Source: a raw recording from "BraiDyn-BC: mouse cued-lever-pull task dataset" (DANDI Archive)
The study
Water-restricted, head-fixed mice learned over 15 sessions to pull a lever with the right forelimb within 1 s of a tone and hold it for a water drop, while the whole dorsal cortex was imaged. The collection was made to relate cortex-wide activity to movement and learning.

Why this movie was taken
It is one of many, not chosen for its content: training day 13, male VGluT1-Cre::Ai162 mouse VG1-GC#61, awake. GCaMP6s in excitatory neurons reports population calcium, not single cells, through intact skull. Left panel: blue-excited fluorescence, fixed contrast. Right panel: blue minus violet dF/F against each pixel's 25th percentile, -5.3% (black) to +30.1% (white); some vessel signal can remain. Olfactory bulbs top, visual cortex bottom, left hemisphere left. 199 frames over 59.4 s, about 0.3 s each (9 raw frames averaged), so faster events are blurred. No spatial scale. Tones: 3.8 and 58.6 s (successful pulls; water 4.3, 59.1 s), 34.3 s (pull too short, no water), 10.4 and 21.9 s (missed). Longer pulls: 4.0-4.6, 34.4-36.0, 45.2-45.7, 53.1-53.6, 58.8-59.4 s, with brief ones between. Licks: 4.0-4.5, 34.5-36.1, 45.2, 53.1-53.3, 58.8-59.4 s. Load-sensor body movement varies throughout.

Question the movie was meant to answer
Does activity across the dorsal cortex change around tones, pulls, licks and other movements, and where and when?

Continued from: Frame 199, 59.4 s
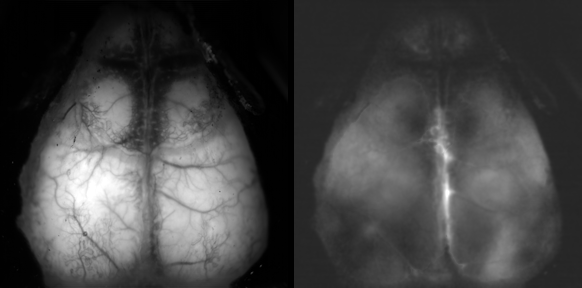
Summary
Excitatory neurons across the dorsal cortex, coupled by thalamic input, long-range axons and the callosum, alternate between shared bilateral states that GCaMP6s reports as population calcium. In one, frontal motor and posterior, often visual, cortex are active around quiet limb/trunk somatosensory cores (14.7, 16.2, 19.8, 28.8, 34.2, 48.3 s). In the other, limb/trunk and lateral somatosensory cortex are active while medial frontal cortex usually lags or falls (25.2, 35.1, 54.3, 59.4 s). This sensorimotor state follows body movement: limb/trunk activity tracks the load sensor over the clip (r = 0.85 across 2-s periods, 0.82 in periods without a pull), including the burst at 9.0 s. Low states follow most pulls (6.3, 26.7, 39.0, 47.7 s), probably through inhibition and lost movement drive, perhaps deepened by blood volume. The network also ignites and collapses within about a second (16.2, 18.3, 19.8, 48.3, 51.0 s), sometimes in a still mouse (18.3, 19.8 s). The raw blue fluorescence shows these surges too, so they are mainly calcium; during pulls the shining midline sinus shows that brain shift or blood signal adds to the picture.

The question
Yes for movement, partly for tones. Limb/trunk cortex rises on both sides around every long pull (near 4.0-5.1, 34.4-36.6, 45.2-46.2, 53.1-54.3 and 58.8-59.4 s) and around lick-free pulls (24.9, 29.4 s), so licking, tone and water are not needed. Separating pulling from the body movement around it is not possible here. Widespread movement-related activity is also known from other tasks (PMC8324299). Frontolateral cortex steps up within about 0.4 s of four of the five tones, including both misses (10.4, 21.9 s) while the load sensor is nearly still; by then it was already rising before the 34.3 s tone, and at 3.8 s the pull overlaps. Nothing is added at 58.6 s, and similar bursts come without tones (13.8, 31.8 s), so a tone response is likely but unproven. Face movement was not measured. One day cannot show learning.

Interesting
1. Frontal cortex was raised before the three tones followed by pulls (3.3, 33.9, 58.2 s) and not before both misses (10.2, 21.6 s). This could mark readiness, but confidence is very low: in this mouse on day 5, four of five rewarded pulls began from low or middling frontal levels. Predict outcome from pre-tone activity across sessions, controlling for movement, before silencing frontal cortex.

2. The olfactory bulbs follow limb/trunk cortex by about 0.3 s (r about 0.7), and recordings from other mice show a similar coupling, so they probably brighten with body movement, perhaps through sniffing. They also rose without limb/trunk activity at 20.4 and 51.6 s. Confidence is moderate in the coupling, low in its cause. Record respiration, whisking and pupil size, then repeat with nasal airflow altered.

3. Brief surges above 10% dF/F also occur in this mouse at rest, without task events, and visual cortex differs between hemispheres (left-right r about 0.6, against 0.9 or more in limb/trunk and frontal cortex): left-dominant at 19.8, 34.2 and 48.3 s, right-dominant at 16.2 s. They could be spontaneous volleys, one-eyed visual drive, or the epileptiform flashes reported in some other GCaMP6 lines (PMC5604087), which are, however, usually symmetric and anterolateral. Confidence is high that they occur, low in the cause. Record local field potentials, track the eyes, and repeat in darkness and in another indicator line.

